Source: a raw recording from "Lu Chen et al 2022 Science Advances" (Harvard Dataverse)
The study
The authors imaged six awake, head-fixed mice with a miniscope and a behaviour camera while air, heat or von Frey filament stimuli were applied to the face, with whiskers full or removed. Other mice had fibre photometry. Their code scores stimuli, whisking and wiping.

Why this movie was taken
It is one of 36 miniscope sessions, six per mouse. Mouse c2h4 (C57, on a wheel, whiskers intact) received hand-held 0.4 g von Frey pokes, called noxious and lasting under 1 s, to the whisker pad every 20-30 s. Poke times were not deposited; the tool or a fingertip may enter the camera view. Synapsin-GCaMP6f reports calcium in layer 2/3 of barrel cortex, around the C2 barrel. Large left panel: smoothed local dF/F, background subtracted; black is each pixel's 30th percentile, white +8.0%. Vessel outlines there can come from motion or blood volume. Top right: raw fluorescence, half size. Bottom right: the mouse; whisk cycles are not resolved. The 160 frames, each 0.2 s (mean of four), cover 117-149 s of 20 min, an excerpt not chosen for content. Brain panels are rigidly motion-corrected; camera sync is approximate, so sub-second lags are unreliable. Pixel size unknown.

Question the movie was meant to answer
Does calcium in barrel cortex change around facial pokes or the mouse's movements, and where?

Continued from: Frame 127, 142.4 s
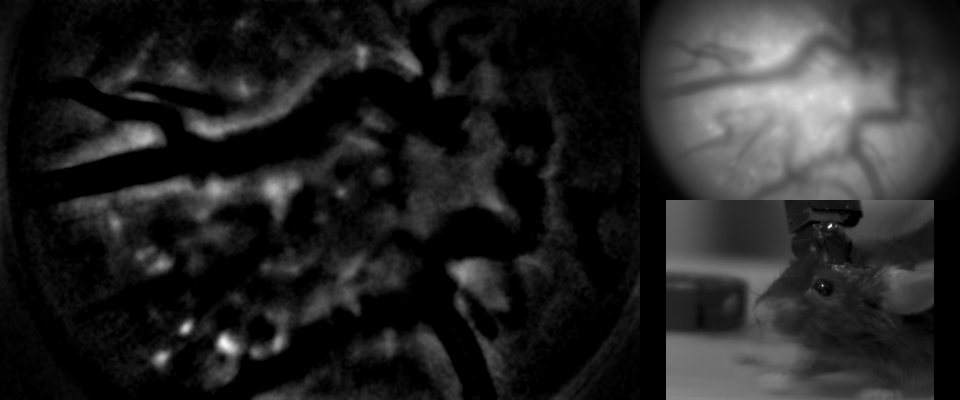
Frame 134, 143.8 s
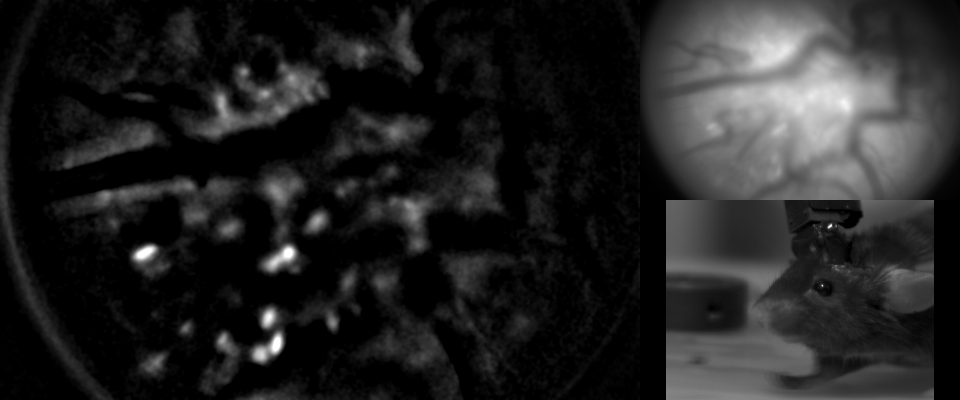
Layer 2/3 recruits further small groups in the two seconds after the probable poke, while the mouse appears to keep stepping. Between the two large vessels, a weak patch becomes a bright, lobed source from 142.6 to 143.4 s and holds, with a compact neighbour rising beside it. Toward the field edge, one member of an existing pair becomes very bright by 143.2 s and also stands out in raw fluorescence. Such build-up and plateau suggest repeated firing in a few cells.

In the group near the lower vessel, the early leader fades after 142.8 s as two neighbours strengthen, so firing probably passes between cells or clusters. The wheel and paws shift with no hand in view, making stepping, whisking or arousal as plausible as a delayed poke effect.

The large vessels' dark bands narrow or fade, suggesting that the blood-volume or focus change is reversing. A rim grows at the field boundary, so displacement may contribute to the granular patch emerging across the large vessel by 143.6 s.

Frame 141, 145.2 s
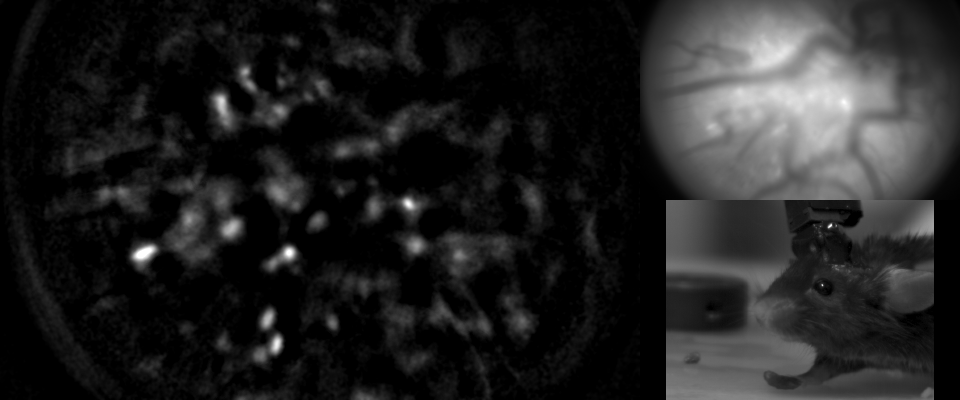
Layer 2/3 keeps many of its compact sources active as the mouse brings its forepaw forward, with no hand in view, and a few change on their own schedules. The lobed source between the large vessels dims gradually and the group near the lower vessel weakens, probably as firing slows. Their round neighbour brightens until about 144.8 s, as does an elongated source across the large vessel, which then holds. The bright cell or cluster toward the field edge sags by 144.8 s, then rebounds at 145.2 s as a soft patch appears beside it. That pairing would fit a fresh burst with nearby neuropil or out-of-focus cells, though one frame cannot establish it.

The large vessel's dark band and its flanking strips fade together, supporting the reversal of a blood-volume or focus change. Much of the granular patch across the vessel fades too, while its compact spots remain, so part of that patch was probably vascular or optical. Three seconds after the probable poke, stepping, whisking or arousal explains this activity at least as well as touch.

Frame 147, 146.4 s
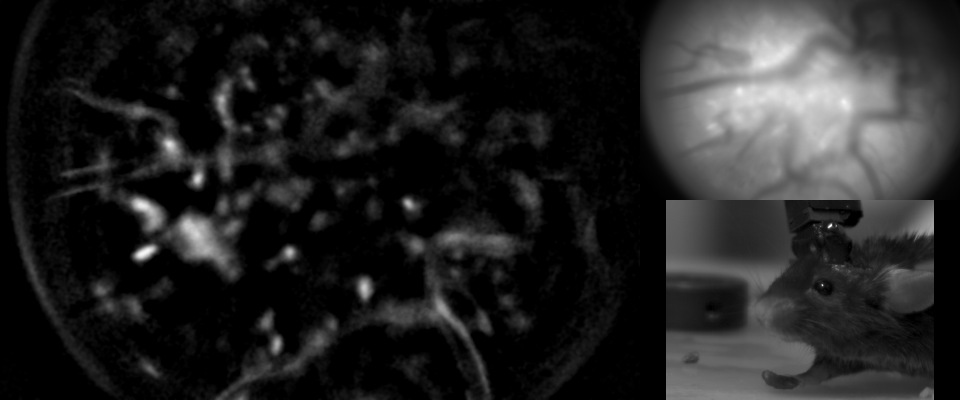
Layer 2/3 shifts its activity into a broader local group while the mouse stays almost still, forepaw planted and no hand in view. The soft patch beside the bright cell or cluster toward the field edge grows until about 146.0 s and then holds, probably from several out-of-focus cells and neuropil. A curved neighbour strengthens from 145.6 to 146.2 s, while the bright source itself dims. This opposite timing corrects my earlier pairing: the patch is not simply a halo from that cell's burst. A small source against the large vessel also sharpens and shows in raw fluorescence, so it is probably a real calcium rise. Many older sources, including the patch's round neighbour, fade as firing probably slows.

The vessels turn bright along their branches, most clearly the lower one from 145.6 s, completing the switch from dark. Falling blood volume after movement would fit, but a focus shift could also sharpen cells. With no visible trigger, lingering arousal, unresolved whisking or local recurrent firing is likelier than touch.

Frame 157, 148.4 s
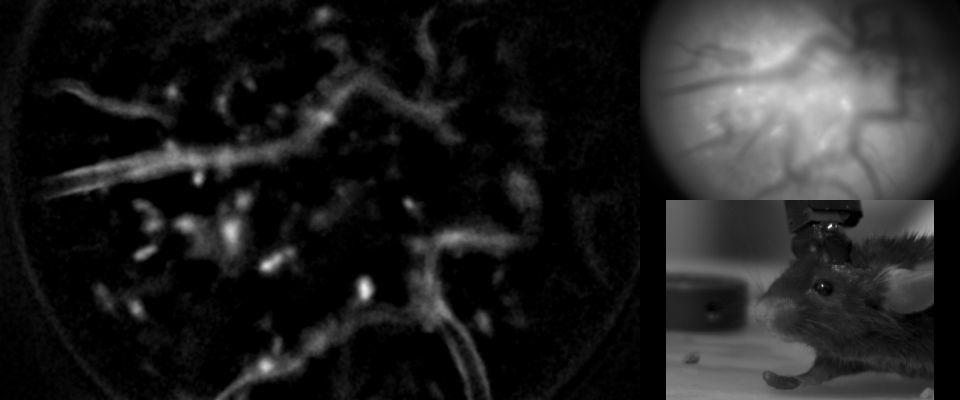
Layer 2/3 hands its activity from the broad patch to compact neighbours while the mouse stays still, forepaw planted and no hand in view. The soft patch fades from about 146.8 s, probably as its cells and neuropil quieten. Beside it, a weak source climbs from 147.0 to 148.0 s and then holds, while a spot nearby brightens and eases. Farther along, a faint source grows into an elongated pair between 147.4 and 148.4 s. These gradual, staggered rises fit repeated firing in a few cells at each site. The compact source above the lower vessel also strengthens, then plateaus. Without a visible trigger, spontaneous activity or unresolved whisking is likelier than touch.

Raw fluorescence falls by about 8% across the field between 146.6 and 147.4 s, most strongly at the soft patch; local subtraction hides the general drop. Widespread quietening of neuropil could do this, but the rim dims too, so an optical change may contribute.

The upper large vessel brightens steadily along its length as its apparent width returns to its resting value, and paired bright edges appear along the lower vessel's branch. Narrowing after movement fits, though displacement or a focus shift remains possible. The bright junction spot beside the upper vessel drops between 147.0 and 147.4 s, within the field-wide fall, so its loss need not mean firing stopped.

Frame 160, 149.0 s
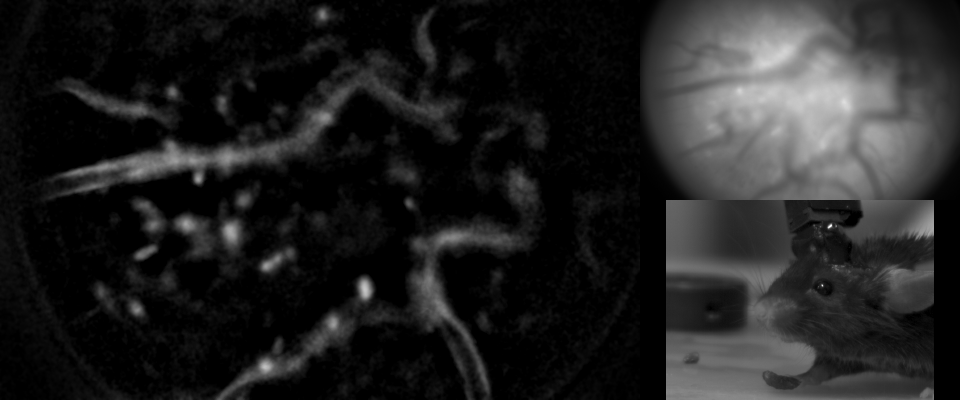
Layer 2/3 activity mostly subsides while the mouse stays still, paw planted, with no filament at the face. The elongated pair that grew until 148.4 s now dims frame by frame, as do the bright cell or cluster toward the field edge and the small source near the lower vessel's bend, probably because firing slows and calcium clears. The compact source above the lower vessel eases only slightly, so its cells are probably still firing. Against this decline, one spot on the lower vessel climbs steadily from 148.6 to 149.0 s. A cell beside or beneath the vessel may be starting to fire, but its position leaves a vascular origin possible.

The vessels stay bright with little change, so a vascular shift poorly explains the dimming.

Across the excerpt, calcium changed in scattered groups around both probable pokes, and the first coincided with a brief, broad burst that the local signal mostly hides. Compact sources were most numerous about a second after each probable poke, while the mouse was stepping. A smaller recruitment began just before stepping without a visible poke, so touch, movement and arousal remain unseparated.

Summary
Touch signals from the whiskers and face reach barrel cortex through the brainstem and thalamus. Layer 2/3 neurons combine them with movement and arousal inputs, usually firing sparsely. Here GCaMP6f showed small groups trading activity over seconds, with one brief, broad burst. At 117.0 s only a few were active. As the mouse began stepping, raw fluorescence rose by about 8% across the field (118.0-119.0 s) and a central group brightened from 118.4 s. At the first probable poke (121.4 s), with a face and paw jerk and a narrowing eye, raw fluorescence jumped by up to about 25% in a patch between the central group and the lower vessel, and was nearly all back by 121.8 s. The central group then surged at 122.4-123.2 s and faded over seconds. Activity passed among scattered sites, with a new focus around a forelimb movement (from 130.3 s), and was mostly quieter by 136.7 s. Scattered neurons were recruited from 137.1 s, before clear stepping at 138.5 s, and the central group rose again by 139.7 s. Around the second probable poke (about 142.0 s), cells near the lower vessel became active, with only a small broad rise. Activity then moved between neighbours and largely subsided by 149.0 s. The large vessels darkened and widened around both stepping periods and recovered afterwards.

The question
Partly. Calcium changed around both probable pokes and around the mouse's movements. The first poke coincided with a broad burst between the central group and the lower vessel, followed by scattered sites: the patch beside the arc by 121.6 s, then the central and lower-vessel sources (122.2-123.8 s). The second came with a weaker broad rise (about 5%, 141.8 s) and a group near the lower vessel toward the field edge (141.6-142.4 s), then neighbours to 143.8 s. Movement without a poke was also associated with activity (from 130.3 s and 137.1 s). In this mouse's whisker-trimmed session, two pokes that visibly bent the filament also came with abrupt field-wide rises and body jerks, so a poke-linked broad signal is likely. But both pokes here fell during stepping, each came with a facial or paw movement, and synchrony is approximate, so the movie cannot separate touch from movement or show that a signal meant pain.

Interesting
1. The broad burst at 121.4 s was the largest change in the excerpt, yet local subtraction nearly erased it. It could be a synchronous response to touch, or come from the jerk and paw contact. That it occurred is fairly certain, since the brain did not shift measurably; its cause is not, and light scattering blurs its true extent [PMC7647397]. Average unsubtracted fluorescence over many timed pokes, sham approaches and spontaneous jerks, with a calcium-insensitive fluorophore.

2. The upper large vessel looked about 25-30% wider and darker at its peaks (121.8-122.6 and 142.8 s), and the widening began before each probable poke, one to two seconds after stepping started. Dilation with locomotion is the best reading, with moderate confidence: defocus would have weakened its contrast, and locomotion dilates arteries in somatosensory cortex [PMC7556878]. Measure diameter with a plasma dye during running with and without pokes.

3. Compact sources began to brighten at 137.1 s, before a slight wheel nudge at 137.7 s and clear stepping at 138.5 s. This could be motor preparation, arousal or unseen whisking. The recruitment is fairly certain, its lead and cause less so. Align many spontaneous step onsets with high-speed whisker video, pupil size and wheel speed.

